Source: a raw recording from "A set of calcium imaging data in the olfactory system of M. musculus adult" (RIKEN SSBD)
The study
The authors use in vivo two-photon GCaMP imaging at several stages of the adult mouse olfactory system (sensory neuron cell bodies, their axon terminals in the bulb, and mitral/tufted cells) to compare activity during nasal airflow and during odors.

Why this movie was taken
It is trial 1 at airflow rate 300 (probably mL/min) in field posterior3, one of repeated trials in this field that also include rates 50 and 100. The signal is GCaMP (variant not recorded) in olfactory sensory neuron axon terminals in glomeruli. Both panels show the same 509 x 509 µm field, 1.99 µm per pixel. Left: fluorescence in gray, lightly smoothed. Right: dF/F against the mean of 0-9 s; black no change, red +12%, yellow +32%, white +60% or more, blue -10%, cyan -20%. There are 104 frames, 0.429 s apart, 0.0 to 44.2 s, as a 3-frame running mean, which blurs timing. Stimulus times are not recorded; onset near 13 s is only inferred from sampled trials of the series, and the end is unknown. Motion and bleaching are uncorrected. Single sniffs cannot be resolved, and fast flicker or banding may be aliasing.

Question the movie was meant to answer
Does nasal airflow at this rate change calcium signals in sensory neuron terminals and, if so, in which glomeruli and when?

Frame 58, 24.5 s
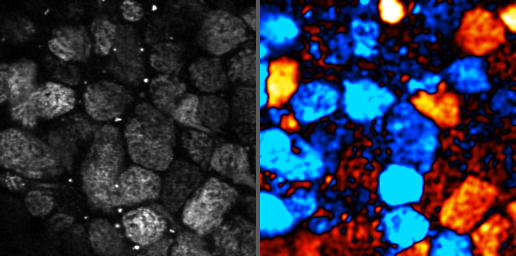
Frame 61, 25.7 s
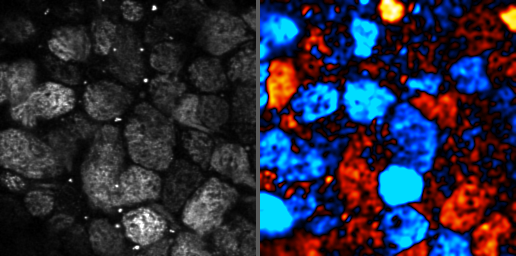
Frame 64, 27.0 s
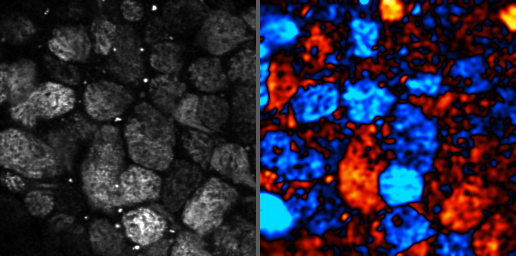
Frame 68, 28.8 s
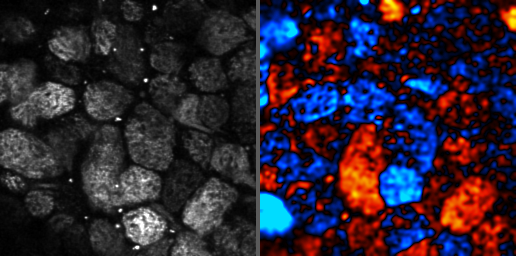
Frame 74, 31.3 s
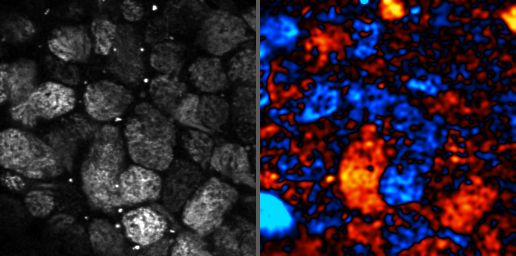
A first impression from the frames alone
Second calcium rise after airflow probably ended: terminals fall to baseline, then refill and hold for about 20 s. Seen: the elongated glomerulus faded during airflow, reached baseline at 24.5 s, climbed across most of its area to about 15% by 31.3 s and was still near 9% at 44.2 s. The oblong and upper-right glomeruli were driven harder but only decayed or held small values. Established: slow calcium clearance or GCaMP decay cannot make a new rise. Inference: this may be an offset or rebound response, release from presynaptic inhibition, or resumed breathing that favours this receptor. Another reading is that the elevated level was already developing and a brief, field-wide loss of input at offset cut a notch into it. The notch and the narrow upper glomerulus's plunge occur at about the same time, which fits that reading.

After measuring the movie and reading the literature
Smell-nerve signal dips then recovers after airflow stops
In all four strong-airflow trials examined, the nerve endings in one smell-processing cluster lost much of their extra calcium signal just as the airflow apparently stopped and regained most of it within seconds, and five of the other 23 clusters measured showed a similar brief dip in at least three of the four trials.

The tests that would settle the cause cannot be run: there is no valve trace, breathing trace, cell-body recording or drug, and the second trials at rates 50 and 100 were beyond the opening limit. One test that could be run went against my first account of the cause.

The observation holds. In trial 1 the elongated glomerulus carries +24% calcium signal late in airflow, falls to +2% at 24.5 s, climbs to about +21% by 29-33 s and holds +13% at the end. The rise is about nine baseline SDs, covers 98% of its pixels and has a sharp outline. It occurs in 4 of 4 rate-300 trials, in 0 of 1 at rate 100 and 0 of 1 at rate 50. Reaching baseline is trial 1 only. Image shift stays within 0.35 px, texture is stable, an unresponsive glomerulus is flat, and there is no consistent gradient from the suppressed neighbour. A running mean of a step makes no undershoot.

The reading as a second activation is weaker. The later level never exceeds the level before offset (0 of 4), and one decay toward a plateau passes through both, leaving a 20-point notch in 4 of 4 trials. Six of 24 glomeruli dip and refill in at least three of four trials, from different starting levels; 16 never do. This favours the reader's alternative, a brief loss cut into a lasting response, but it is shared by a minority and not field-wide. Against this, a decay fitted only before offset falls below the later level in three trials, so rebound remains possible.

The cause is untested. I first proposed that high-flow excitation masks slower suppression and ends first. Among eight glomeruli suppressed at low flow, the three that dip are exactly those less suppressed at 300, which fits. But three of six dipping glomeruli, including this one, are not clearly suppressed at low flow, and across 24 the notch follows neither the low-flow level nor the masking index. A mixture of other glomeruli fits poorly, and recovery here is faster than elsewhere. Residual airflow, a breathing change or presynaptic inhibition remain open. The tail is also seen in the oblong glomerulus and is unexplained.

The probable source paper could not be opened. The nearest paper opened reports OFF responses after odors in mitral/tufted glomeruli (PMC13066794); others report airflow and pressure responses in sensory glomeruli (PMC6768483) and biphasic glutamatergic input (PMC8059884). What remains new is the dip and refill at airflow offset in sensory terminals, in one field, probably one animal.

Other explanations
(a) Separate offset or rebound excitation of this receptor type. For: repeatable rise, fastest recovery of those fitted, pre-offset decay undershoots the later level in most trials. Against: never exceeds the pre-offset level; dip shared by 5 others. 20-25%.
(b) Valve-closing pressure transient or residual flow passing through a low-flow, suppressive regime. For: 3 glomeruli suppressed at low flow fall to that level or below at 300 offset. Against: 3 of 6 dippers are not clearly suppressed at low flow; several seconds is long for plumbing. No flow trace. About 20%; it would give the same notch.
(c) Breathing change or pause at offset. For: shared timing. Against: 16 of 24 glomeruli never dip; tonic ones such as 'bright' and 'below' only recover. No breathing trace. About 10-15%.
(d) Presynaptic (GABA-B/D2) inhibition outlasting excitation. Untestable without cell-body imaging or drugs; a possible mechanism for the suppressive part.
(e) Motion, focus, bleaching, neighbour bleed. Against: 4 of 4 repeats, flat texture correlation, flat r2, no consistent neighbour gradient. Repeatable axial motion was only tested indirectly. Under 5%.
(f) Processing: a 3-frame mean of a step makes no undershoot (simulated); fixed-contrast coding has under 0.5% saturation in this glomerulus. It blurs timing by about 0.4 s. Under 2%.
(g) Slow calcium clearance or GCaMP decay alone cannot produce the rise; it may contribute to the tail.

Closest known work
Nearest: PMC13066794 (passages opened): mouse bulb glomeruli show OFF responses after odors, including suppression after offset and rebound after suppression, lasting long. Same: offset-locked, persistent. Differs: postsynaptic dendrites, odor; it says sensory neuron activity largely ceases after odor offset. Left as new: a dip and refill at airflow offset in sensory neuron terminals.
PMC6768483 (passages opened): OSN glomeruli respond to clean air and vacuum changes; dorsal glomeruli show mild suppression, especially at intermediate pressure changes. Same: sensory input, non-odor, flow-dependent. Differs: no dip and refill in the passages read.
PMC8059884 (passages opened): glutamate signals on mitral/tufted dendrites can be biphasic (3.5% of pairs) or return slowly to baseline after odor offset. Same: mixed excitation and suppression at input level, long tails. Differs: odor.
PMC13116878 (passages opened): basal glomerular activity depends on nasal airflow; cites earlier work for about 50% of glomeruli being airflow-responsive. No offset dynamics in the passages read.
PMC7335155 (passages opened): inhibitory OSN responses in glomeruli; airflow constant. PMC11021479 (passages opened): odor responses. Neither covers airflow offset in the passages read.

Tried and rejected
Unmasking as a rule across the field: failed across 24 glomeruli (rho -0.12 and -0.22, not significant); survives only as a post hoc 3-of-3 versus 0-of-5 split among low-flow-suppressed ones. Template mixing of other glomeruli: poor fit. Exponential from pre-offset data only: undershoots the later level in trials 1-3, with a poorly constrained asymptote in trials 1-2. Registration and texture correlation: no support for an artefact. Small bright specks as focus controls: noisy, some saturated, changes up to 25%, not used. Distance and position along the glomerulus: no consistent gradient. Subtraction of r2: effect remains. Running-mean simulation: no undershoot. The rate-50 post-flow rise was discounted because its baseline drifts (SD 4.0).
Needed but not possible here: valve and breathing traces, cell-body imaging, receptor blockers, a structural channel, unaveraged frames, the second 100 and 50 trials (opening limit reached).

